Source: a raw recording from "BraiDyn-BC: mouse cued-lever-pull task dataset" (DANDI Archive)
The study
25 water-restricted, head-fixed mice were trained over 15 sessions to pull a lever with the right forelimb within 1 s of a tone and hold it for water, while the whole dorsal cortex was imaged. Rest and, under anaesthesia, sensory stimulation were also recorded.

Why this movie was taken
It is one of many recordings collected to relate cortex-wide activity to movement and learning; it was not chosen for its content. Awake female VG1-GC#127 (VGluT1-Cre::Ai162, 193 days old), training day 1. GCaMP6s in excitatory neurons, seen through intact skull, reports population calcium, not single cells. Olfactory bulbs top, visual cortex bottom, left hemisphere left. Left panel: blue-excited fluorescence, fixed contrast. Right: blue minus violet dF/F against each pixel's 25th percentile in the clip, -6.4% (black) to +29.2% (white); some blood-flow signal remains on vessels. Excerpt of 59.4 s, 199 frames, about 0.3 s apart, each averaging 9 raw frames; spatial scale not recorded. Tones (0.2 s): missed at 3.9, 11.7, 17.6 s; followed by successful pulls at 22.6, 33.8 s. Water: 23.6, 33.9 s. Main lever pulls: 23.5-26.0, 29.8-30.4, 33.8-43.8 s, plus brief others; licks mostly overlap pulls, also 18.5-19.5 s.

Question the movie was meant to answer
Does dorsal cortical activity change around tones, pulls, licking or water, and if so where and when?

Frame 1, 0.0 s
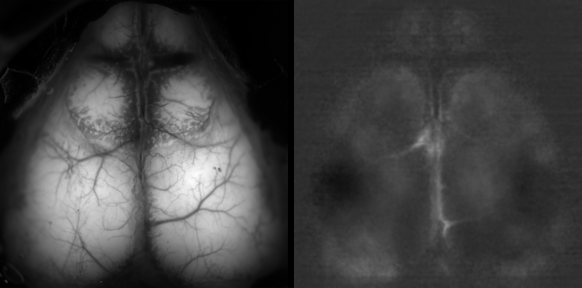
The excitatory neurons of both cortical hemispheres are only a few percent above baseline as a brief pull and lick contact, both recorded at 0.0 s, end well before the first tone at 3.9 s. Faint, roughly mirror-image elevations cover the frontal motor areas and the posterior, visual part of cortex, the latter more clearly on the left, while a patch of lateral cortex, probably whisker or other somatosensory territory, sits below baseline on the left and more weakly on the right. Because baseline is the 25th percentile of this clip, zero means relatively quiet, not silent, and some of this activity may belong to the movement just made.

GCaMP6s brightens when spiking lets calcium into these VGluT1-expressing cells, then decays over a second or so, so each patch sums many somata and much neuropil. In other mice, callosal and thalamic connections often make the hemispheres rise and fall together, and movement and arousal recruit wide areas. This first-day animal is only beginning to link tone, right-forelimb pull and water; the test is whether left forelimb motor and sensory cortex, tongue and jaw areas, or the whole mantle respond.

The brightest structures, along the midline, match the superior sagittal sinus and its draining veins, so they report a vascular or movement-linked optical change, perhaps tied to the lick, rather than firing.

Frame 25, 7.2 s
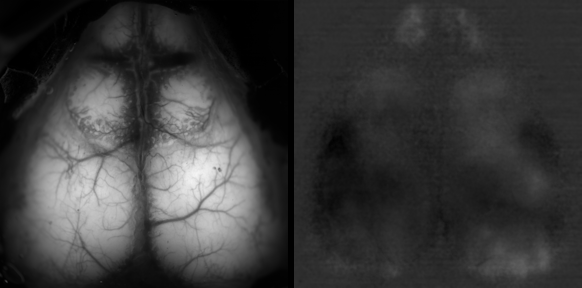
The cortex passes through a nearly brain-wide activation tied to a small movement: a brief lever pull at 5.3 s with licks at 5.3-5.5 s. At 4.8 s, 0.9 s after the missed tone, lateral, probably whisker, cortex is already slightly raised on both sides with a fainter medial frontal partner, while posterior cortex stays low. As the pull starts, excitatory populations in both frontal areas climb to 7-10%, then lateral sensorimotor and paired medial somatosensory cortex join. Visual cortex comes last, peaking near 16% on both sides at 6.3 s, and by 7.2 s only weak activity remains, clearest in right visual cortex.

The strong phase follows the movement better than the tone 1.4 s earlier, so motor drive, limb and mouth feedback and arousal probably produce it; the small early lateral rise could be whisking or preparation. Left visual cortex was already somewhat active at 0-2.4 s, so regions also fluctuate independently.

The olfactory bulbs rise before the tone, by 3.6 s, and peak at 6.3 s, possibly through sniffing-driven mitral and tufted cells, then fall back.

The midline venous signal, gone by 0.6 s, flares to 16% at 5.4 s with the licks and is gone by 6.0 s, too briefly for ordinary blood-volume change, so it probably marks licking or head movement.

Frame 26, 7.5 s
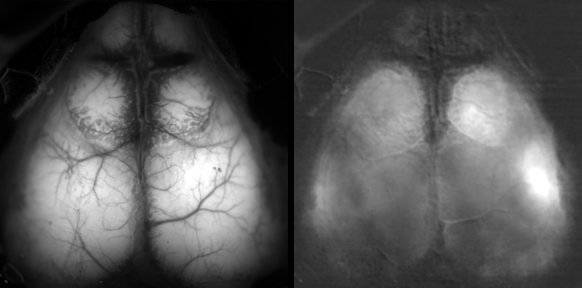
Within a single 0.3 s step, excitatory neurons across much of both hemispheres fire together as the mouse makes a brief lever pull at 7.5-7.9 s, with licks from 7.7 s. Activity is greatest in right lateral cortex, about 24%, probably posterior whisker or adjoining auditory/secondary somatosensory territory, with a partner at the left lateral edge less than half as strong. Both frontal motor areas also rise, to 16% on the left and 22% on the right, with a hot spot in right medial frontal cortex, while visual cortex barely rises and the olfactory bulbs lose their earlier lead.

In other mice, whisker sensory and motor cortex excite each other, so pairing of lateral and medial frontal foci suggests whisking or contact accompanying the movement, perhaps mainly by the left whiskers. No tone explains it. The pull itself was made with the right forelimb, so the right dominance does not favour a purely forelimb command; orofacial and postural components probably matter more.

Vessels and off-brain edges are faintly outlined, so the brain shifted, but by under a fifth of a pixel, far too little to make the broad patches. The sharp frontal borders may follow overlying bone and vessels rather than area boundaries.

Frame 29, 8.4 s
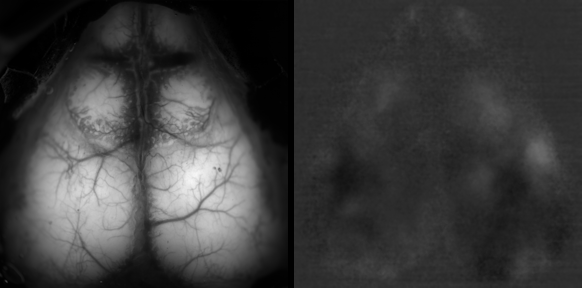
The excitatory populations fall back from the burst within about 0.9 s as the brief pull and licks end at 7.9 s, and no later part of the cortex takes over from them. Both frontal areas and the right lateral peak fade at the same pace, keeping about three-quarters of the signal after 0.3 s and about an eighth or less after 0.9 s. A focus further forward in right lateral cortex, perhaps face or secondary somatosensory territory, holds on longest, with a faint partner in right frontal cortex. Orofacial input around the licks could keep these two active.

Patches of lateral parietal cortex, probably whisker territory, dip slightly below baseline, more clearly on the left. Firing may have dropped there, or blood responses may be imperfectly subtracted.

The midline sinus and its veins flare at 7.8 s, with the licks, and are almost gone by 8.1 s, too briefly for ordinary blood-volume change alone, so they probably mark the licking movement. The cortical fall, by contrast, is not clearly too fast for the sensor: GCaMP6s half-decay averaged 0.36-0.65 s in Thy1 transgenic mice (PMC4177405). Much of the broad rise can therefore be real firing around the movement, ended by a prompt fall in drive.

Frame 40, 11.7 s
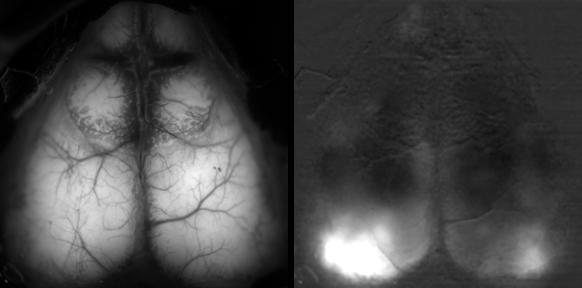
Excitatory neurons in posterior, largely visual cortex switch from low to intense activity by 11.7 s, far more strongly on the left, where the response exceeds the display range. A smaller focus lies in right lateral visual cortex, and posterior medial cortex, probably retrosplenial, rises weakly. At 11.4 s this left territory was still below baseline, so it gained about 30% within one step.

The onset coincides with the third tone, but frame averaging leaves their order uncertain. The first tone evoked no comparable response, and auditory cortex lies further laterally. No pull or lick is recorded, and the load sensor is at its lowest of the recording so far, so a body movement is unlikely; a stronger right-eye visual input, an orienting response or a spontaneous event starting in visual cortex is plausible. Embossed vessels show a shift of under a fifth of a pixel, which cannot make so regional a response.

Earlier, somatosensory and posterior cortex had fallen to about 3-4% below baseline on both sides at 9.0-9.6 s, while the lateral frontal areas stayed only 1-4% above it and faded by 9.6 s, so no second activation followed the burst. By 11.1 s the olfactory bulbs had recovered from a dip, while sensorimotor cortex stayed low and remains so, giving no sign of a forelimb command.

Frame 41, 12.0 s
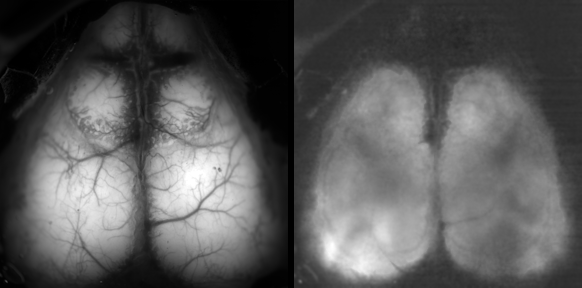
Excitatory neurons across almost the whole dorsal cortex join in within one 0.3 s step, turning the posterior response into a bilateral activation. Frontal cortex, slightly below baseline at 11.7 s, rises to about 15% in mirror-image medial patches, probably secondary motor cortex; lateral sensorimotor and somatosensory cortex rise by about 10-12%. The blue-excited fluorescence itself rises by as much, so violet subtraction did not create the burst, and the olfactory bulbs do not change, which argues against a light fluctuation. The sinus stays darker than the cortex beside it.

In left visual cortex, the intense core weakens while separate foci remain at its lateral edge and anteromedial border, perhaps higher visual areas driven by primary visual cortex. This fall, from roughly 31% to 22% in the blue-excited signal, is within reach of GCaMP6s decay.

The spread follows the missed tone closely, so orienting to it is plausible. Yet visual cortex was already active by 11.7 s, no pull or lick is recorded, and the load sensor is near its minimum. The same mouse, at rest on training day 7, shows similar bilateral bursts lasting one or two frames, about every 1-2 s during a still period, so a spontaneous quiet-state burst is at least as likely. The pattern does not resemble a focal right-forelimb command.

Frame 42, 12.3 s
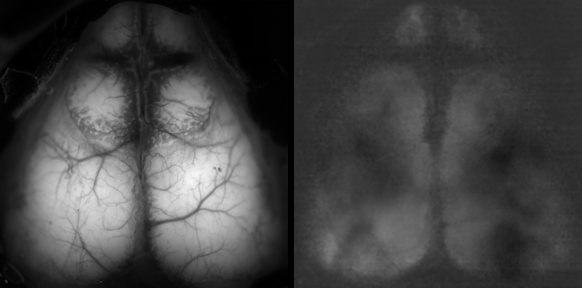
The cortex-wide activation collapses within one 0.3 s step, leaving activity where the response was already concentrated. In left visual cortex, excitatory neurons stay modestly elevated at the lateral edge and in the anteromedial territory, now extending toward the midline, probably into retrosplenial cortex. These persisting sites are the clearest sign of continued firing, perhaps in higher visual areas.

Both medial frontal areas keep a weak elevation, while anterolateral and somatosensory cortex drop to within 1-2% of baseline, parts of them and part of right visual cortex below it. Those areas keep at most a fifth of their peak, faster than GCaMP6s decay alone should allow given half-times of 0.36-0.65 s in Thy1 transgenic mice (PMC4177405). The blue-excited signal falls just as fast and the brain hardly shifts, so neither violet subtraction nor motion explains it; silencing after a synchronous burst, perhaps with blood absorption pulling the signal down, is a better guess. Bursts in this mouse at rest on day 7 can end as quickly.

The olfactory bulbs rise by only about 2%, too little to build a relation with cortex on. No left forelimb focus appears and no pull or lick is recorded, consistent with the missed tone.

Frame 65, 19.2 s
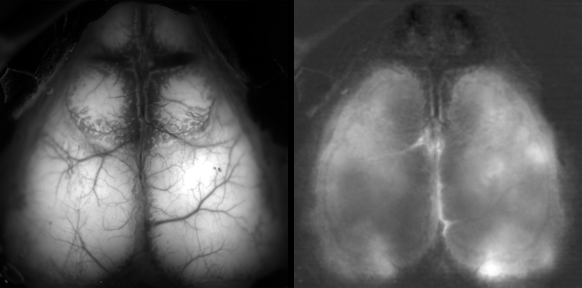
Excitatory neurons across both hemispheres are strongly active at 19.2 s, during a licking bout (18.5-19.5 s) without a lever pull. Visual cortex leads: it rises at 18.3 s, to 14% on the right and 5% on the left, 0.7 s after the missed tone and while sensorimotor cortex is still near baseline. Once licking starts, anterolateral frontal and lateral sensorimotor cortex reach about 15%, and the right side peaks laterally and in posterior visual cortex. Tongue and jaw drive could explain the anterior part, but not the visual lead, which arousal, orienting or a slow tone-related response may explain.

An earlier bilateral surge, led by the paired medial somatosensory areas and anterolateral cortex, peaked at 14.7-15.0 s after a brief pull at 13.7 s with licks to 14.6 s, so both surges accompany licking. It faded by 16.8 s. It had followed a deep bilateral trough at 12.6-13.5 s, after the burst, during which right visual cortex alone flared to 10%.

Right lateral cortex repeatedly forms the same focus. The midline sinus brightens during both lick bouts and fades when they end, so it follows the mouth movement rather than cortex. The olfactory bulbs rise with cortex near 15.6 s and fall at 18.0 s while sensorimotor cortex is also low.

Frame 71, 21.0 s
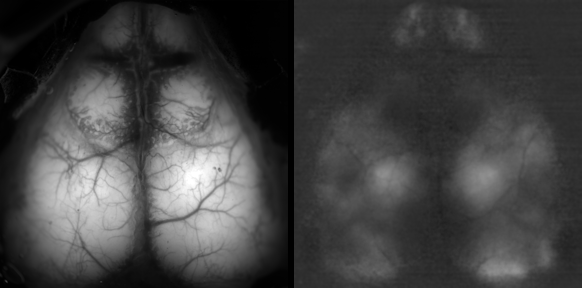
The excitatory populations settle from a broad surge into a mirror-image pair of somatosensory foci, as the licking bout ends at about 19.5 s. These foci lie medially, behind the frontal areas, probably in hindlimb or trunk cortex. The right one stands out first, by 19.2-19.5 s; both peak at 19.8-20.1 s, at 22% on the right and 18% on the left, and remain near 10% at 21.0 s. The load sensor shows above-average body movement at 18-20 s, so stepping or a posture shift is a reasonable source; a right-forelimb command should instead favour a more anterior left site.

Frontal cortex fades faster, its medial parts reaching about baseline by 21.0 s, and the right lateral focus also weakens, while the posterior edge of right visual cortex persists. The midline sinus signal drops as the licks stop, by 19.8 s, while cortex stays high, and the foci then decline over about a second, as GCaMP6s would. Both support real firing here, so the vascular or movement-linked signal applies mainly to the vessels and edges.

The olfactory bulbs climb from below baseline at 19.2 s to about 7% by 20.1 s, lagging the cortex, perhaps with renewed sniffing.

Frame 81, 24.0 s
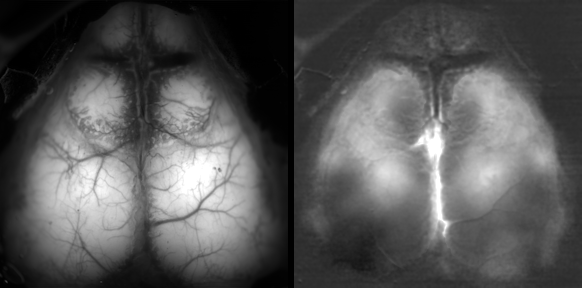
The cortex passes from a lull into its first activation around a rewarded pull, and excitatory neurons in left sensorimotor cortex lead it. Licking begins at 22.9 s, 0.3 s after the tone, and the first small frontal rise appears with it. At 23.1 s a band from left lateral frontal cortex back to the medial somatosensory focus exceeds its right counterpart, and by 23.4 s, as the main pull starts, the probable left forelimb zone stands at 17% against 9% on the right, the largest left bias so far. This side fits a right-forelimb command or early limb movement. By 24.0 s, after water, both hemispheres are strongly active, most in the paired somatosensory foci, about 20%, and anterolateral frontal cortex, about 16%, probably through licking, posture and limb feedback. Left medial frontal cortex rises less, and left visual cortex dips just below baseline.

Beforehand, the somatosensory foci had faded by 21.9 s while right visual cortex flared alone; faint, paired midline strips, probably retrosplenial, appeared around 22.5 s.

The sinus brightens from 22.8 s, with the licks, while the brain shifts by barely a tenth of a pixel, so motion poorly explains the left-first order. Licking before the pull means one trial cannot separate tone, tongue and forelimb.

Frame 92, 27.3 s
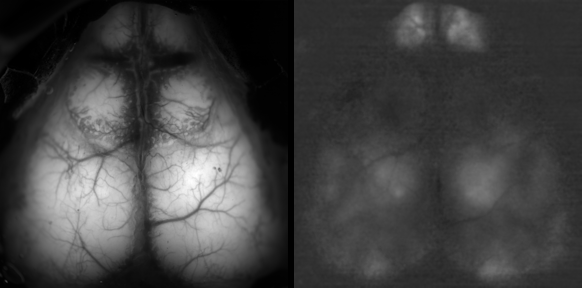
Excitatory populations wind down from the rewarded pull, leaving the medial somatosensory pair as the most persistent cortical foci. Anterolateral frontal cortex falls from 17% to about 8% by 25.2 s, while the lever is still being pulled and the mouse still licks, and nears baseline by 27.3 s. The somatosensory foci peak at 24.3-24.6 s, near 24%, and outlast the end of the main pull at 26.0 s by over a second, though a brief further pull at 26.5 s may help sustain them. The two foci are now about equal, so the left lead was confined to pull onset. The load sensor shows strong body movement at 24-26 s, so trunk or hindlimb feedback, or postural adjustment, probably sustains both sides better than a right-forelimb command would.

Left visual cortex recovers from its dip, and the posterior edge of right visual cortex rises by 25.2 s and lingers. A left band behind the somatosensory focus, probably parietal, appears by 26.1 s and fades by 27.3 s.

The olfactory bulbs climb as cortex falls, peaking near 12% at 26.4-27.0 s, repeating the lag seen at 21.0 s, possibly with sniffing. The sinus signal weakens once licks stop at 25.9 s and is largely gone by 26.7 s, so it tracks licking here.

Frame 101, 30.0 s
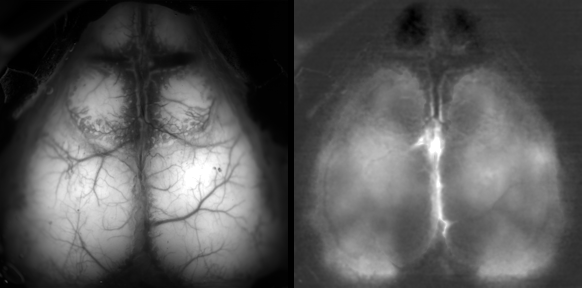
The cortex drops into a lull, then activates broadly around an unprompted lever pull with licking, so neither a tone nor water is needed for this pattern. By 28.2 s excitatory populations in lateral frontal and sensorimotor cortex are below baseline on both sides, and the medial somatosensory pair fades to about 2% by 29.1 s. Smaller lateral foci, probably whisker cortex, persist, while visual cortex strengthens on both sides to 7% by 29.1 s, before the movement, perhaps with arousal.

At 29.4 s, as licking begins and about 0.4 s before the main pull, the somatosensory areas, probable forelimb zones and visual cortex rise together, while anterolateral frontal cortex is still at baseline and joins 0.3 s later. Early rises may therefore reflect tongue, jaw and body movement as much as pull preparation. At 29.7 s, as the pull starts, the left forelimb zone reaches 16% against 12% on the right, a smaller version of the 23.4 s bias, so a right-forelimb contribution remains possible. Posterior medial cortex, probably retrosplenial, is only weakly recruited.

The midline sinus returns with the first licks, fitting a movement-linked vascular signal. The olfactory bulbs fall below baseline by 28.5 s and stay there, leading the cortical surge rather than mirroring it.

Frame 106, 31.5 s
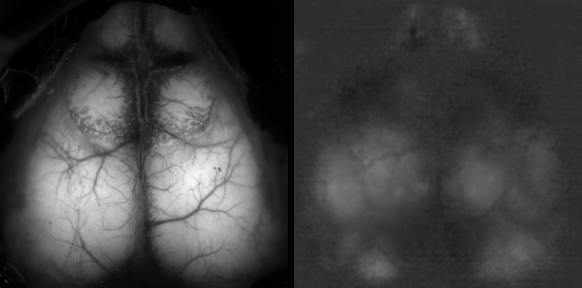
The excitatory populations wind down from the unprompted pull, which ends at 30.4 s, repeating the front-to-back order of the rewarded one even without water, though the mouse had also licked until 30.2 s. Anterolateral frontal cortex fades through 30.9 s and reaches baseline by 31.5 s, with a patch below it, while the paired medial somatosensory foci sharpen, the right peaking near 20% at 30.3 s, and then decay over about a second, as GCaMP6s would. The load sensor again shows body movement at 30-32 s, and the pair recurs across pulls and licking, so trunk or hindlimb feedback from posture remains likelier than reward or a right-forelimb command.

The right lateral focus fades from 30.6 s. Left lateral cortex, probably whisker territory, holds on as a second focus beside the medial one, leaving left somatosensory activity broader than right well after the pull; a left bias is therefore not specific to pull onset. Visual cortex also outlasts frontal cortex, while probable retrosplenial cortex stays weak throughout.

The sinus signal falls away by 30.6 s, just after the last licks, again tracking mouth movement more than cortex. The olfactory bulbs rebound by 30.9 s, then weaken, another rise after movement possibly driven by sniffing.

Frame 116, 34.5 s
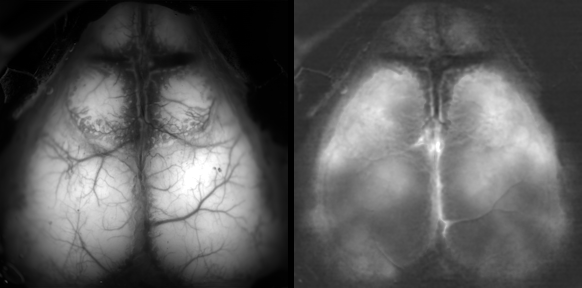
The cortex passes through another lull and then into its strongest anterolateral frontal activation around a pull. The medial somatosensory pair is gone by 32.1 s, leaving lateral foci, probably whisker cortex, that fade next. At 33.0 s visual cortex and the olfactory bulbs are below baseline, while faint mirror-image frontal bands and midline, probably retrosplenial, strips appear. Similar strips preceded the first rewarded pull, perhaps marking a shift in arousal or preparation.

Licking begins at 33.4 s, and the sinus flares at 33.6 s with cortex only at about 2-5%, so movement began before the tone. Tone and main pull both fall at 33.8 s, so this "success" was probably self-initiated rather than a learned response.

Both hemispheres rise by 33.9 s without a left lead, and the probable forelimb zone soon favours the right, weakening the earlier left bias as a consistent right-forelimb signature. By 34.5 s, after water, anterolateral frontal cortex, near 20%, exceeds the returning somatosensory pair, near 17%, which is weaker than at the first rewarded pull; this fits added tongue and jaw drive. Sinus and cortex peak at different times, so shared motion alone cannot explain this rise.

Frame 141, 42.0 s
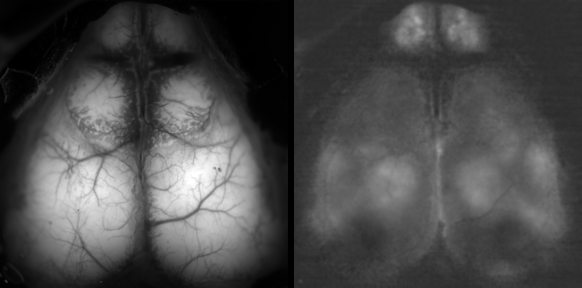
Excitatory neurons shift from a broad activation to sustained, selective somatosensory activity during a pull recorded until 43.8 s, with licking recorded until 43.6 s. Anterolateral frontal cortex falls from 20% to about 10% by 35.7 s and 3-4% by 38.4 s although pulling and licking both continue, so frontal drive marks the start of the combined movement far more than its maintenance. The medial somatosensory pair sharpens, stays at 15-19% until 38.7 s and is still 12% at 42.0 s. That far outlasts GCaMP6s decay, so continued firing is likely, and the load sensor shows high body movement throughout, which fits trunk or hindlimb feedback while bracing.

Visual cortex dips below baseline on both sides at 37.5-37.8 and again near 40.2 s, with the right staying lower between, through reduced firing or imperfect blood correction. A weaker frontal and right lateral rise around 41 s leaves paired lateral foci by 42.0 s, the right stronger.

The olfactory bulbs climb from pull onset and peak near 11% at 41.4-42.3 s, mid-pull, so their rises are not confined to the end of movement. The sinus signal stays raised, at 9-26%, throughout this lick bout, with the weaker values at 38.4 and 42.0 s perhaps reflecting less vigorous licking.

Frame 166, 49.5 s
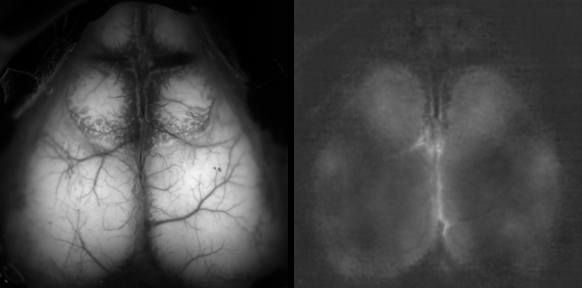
The cortex switches between two paired networks once the long pull ends at 43.8 s. The medial somatosensory pair persists at 44.4 s, but by 45.6 s it has nearly gone, and excitatory neurons in lateral and medial frontal cortex are strongly active on both sides, the right more. This coincides with the start of a brief pull (45.7-46.2 s) and licks (45.7-46.1 s) and repeats the pattern at the 7.5 s pull, so this network, perhaps whisker sensory and motor areas, probably engages as short movement bouts begin. The sinus flares 0.3 s later, at 45.9 s, so the first frontal-lateral firing is not its reflection. The medial pair then rises to about 10% and at 47.1 s outlasts the rest, repeating the front-to-back order in miniature; a posture shift remains a guess.

Anterolateral cortex drops well below baseline by 48.3 s, deepest on the right, while visual cortex rises. Quieter firing or uncorrected blood volume could explain this. Medial frontal cortex recovers from 48.9 s, just before licks at 49.2 s and a brief pull at 49.3 s, and peaks at 49.2 s together with paired midline, probably retrosplenial, cortex, so preparation is possible. By 49.5 s both are easing.

The olfactory bulbs are low during the frontal-lateral burst, raised with the medial pair and low again in the trough.

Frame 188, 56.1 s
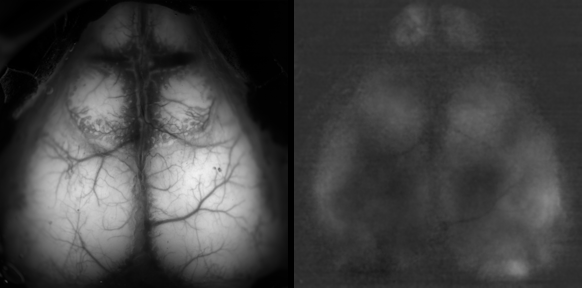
The cortex keeps cycling through its familiar networks without tone or water, mostly around small movements the mouse initiates itself. Both frontal areas weaken by 50.4 s, then medial frontal and midline, probably retrosplenial, cortex flash to about 10% at 51.0 s, before licks at 51.5 s and a brief pull at 51.9 s. The sinus flares with those licks at 51.6 s over only weakly active cortex, so it does not measure cortical firing. The medial somatosensory pair follows, peaking at 52.2-52.5 s near 10%, the right slightly stronger, and is fading by 52.8 s, while visual cortex falls below baseline, deepest on the right; blood correction could contribute.

From 53.4 s faint medial frontal patches and midline strips persist until a broad bilateral frontal and sensorimotor rise at 54.6-54.9 s, with licks and another brief pull. Similar strips preceded both rewarded pulls, so they more likely mark arousal or movement preparation than the task.

By 56.1 s excitatory populations in frontal and lateral cortex are rising again around a dip where the medial pair had been, as a new pull begins at about 56.3 s, with foci in right lateral and posterior visual cortex. The olfactory bulbs, below baseline at 54.0 s, are modestly raised, so low bulbs do not go with frontal-lateral activity consistently.

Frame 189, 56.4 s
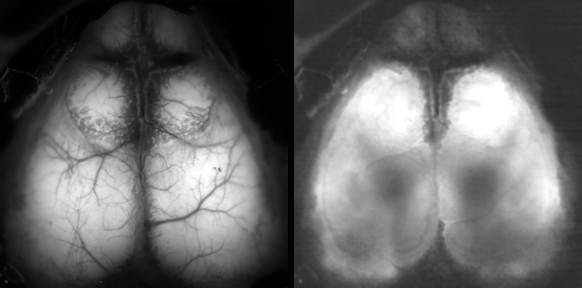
Excitatory populations across almost the whole dorsal cortex surge together within one 0.3 s step, during a brief self-initiated lever pull (56.3-56.9 s) with licks from 56.5 s but no tone or water. Both frontal areas jump from 2-5% to 24-29%, parts of them beyond the display range, lateral cortex rises to 18-25%, and paired midline strips, probably retrosplenial, stand out. The medial somatosensory pair reaches only 8-9%, leaving mirror-image dips, so the pattern already present at 56.1 s is amplified rather than replaced. The same frontal-lateral emphasis opened the brief pulls at 7.5 and 45.6 s, so motor drive, whisking or an abrupt arousal change at movement onset probably recruits these networks while trunk or hindlimb input stays weak.

The blue-excited fluorescence rises by the same amount, about 25-30% frontally, so violet subtraction did not create the surge, and the brain shifts by less than a tenth of a pixel. Vessels and off-brain edges appear faintly, so some optical contamination remains, but the bulk of the rise is a calcium-dependent candidate. One step to this size, shared by both hemispheres, implies highly synchronous firing. The olfactory bulbs change by only about 2%, so the surge is not a general brightening.

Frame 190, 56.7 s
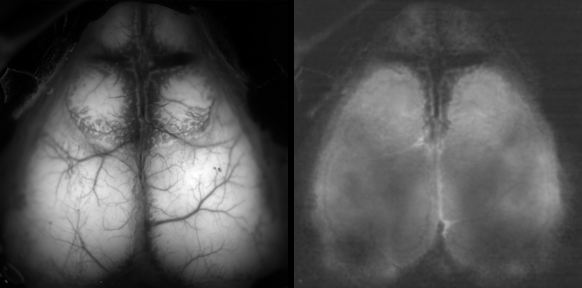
The surge halves within one 0.3 s step while the brief pull and licks are still running, leaving the excitatory populations in the frontal-lateral pattern seen at 56.1 s. Both frontal areas fall from 24-29% to 10-15%, a moderate, mirror-image elevation, and right lateral cortex keeps a weaker focus at its edge. The medial somatosensory pair hardly changes, so its contrast with frontal cortex shrinks because its neighbours fall. Faint midline strips, probably retrosplenial, persist beside it.

Halving in 0.3 s is fast but near the range for this sensor, with half-decay averaging 0.36-0.65 s in Thy1-GCaMP6s mice (PMC4177405). The blue-excited signal falls alike, so subtraction error is not the cause, and a uniform brightness error would not spare the somatosensory pair; a brief synchronous discharge with little firing after it is the simplest reading. Some other GCaMP6 lines show epileptiform events, mostly anterolateral and bilaterally symmetric (PMC5604087). This surge shares that shape but comes with a movement, so imaging alone cannot call it abnormal.

The midline sinus now stands out against the falling cortex, during the licks, again separating its signal from cortical activity, while the olfactory bulbs stay modestly raised.

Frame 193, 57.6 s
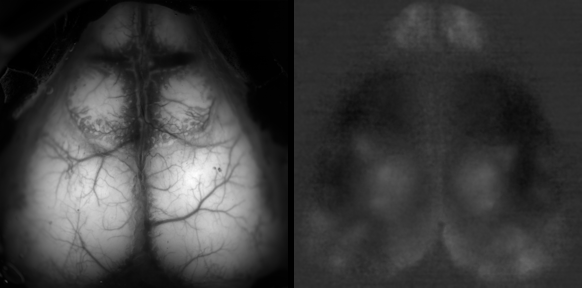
The cortex swaps its frontal-lateral network for the paired medial somatosensory foci as the brief pull ends at 56.9 s, then sinks into another regional trough. By 57.0 s both frontal areas are weaker, while excitatory neurons in right lateral cortex, probably whisker territory, form brief foci that fade by 57.3 s. The medial pair then stands out at 8-9%, slightly above its level during the surge but largely unmasked as its neighbours fall, and weakens to 4% by 57.6 s. This repeats, within a second, the front-to-back order of the longer pulls, and body movement on the load sensor is above the clip's quiet level, so trunk or hindlimb feedback from a posture shift is likely.

Frontal and lateral cortex fall 1-4% below baseline on both sides by 57.6 s. The trough largely matches the territory that had just surged, as after the 45.6 s burst, and it is present in the blue-excited signal too, so inhibition after the burst or a delayed, undercorrected blood-volume rise is more plausible than a subtraction error.

Small foci in lateral visual cortex emerge on both sides, the right stronger. The olfactory bulbs stay modestly raised at 3-4%, perhaps with sniffing, and the sinus signal fades by 57.3-57.6 s, after the licks end.

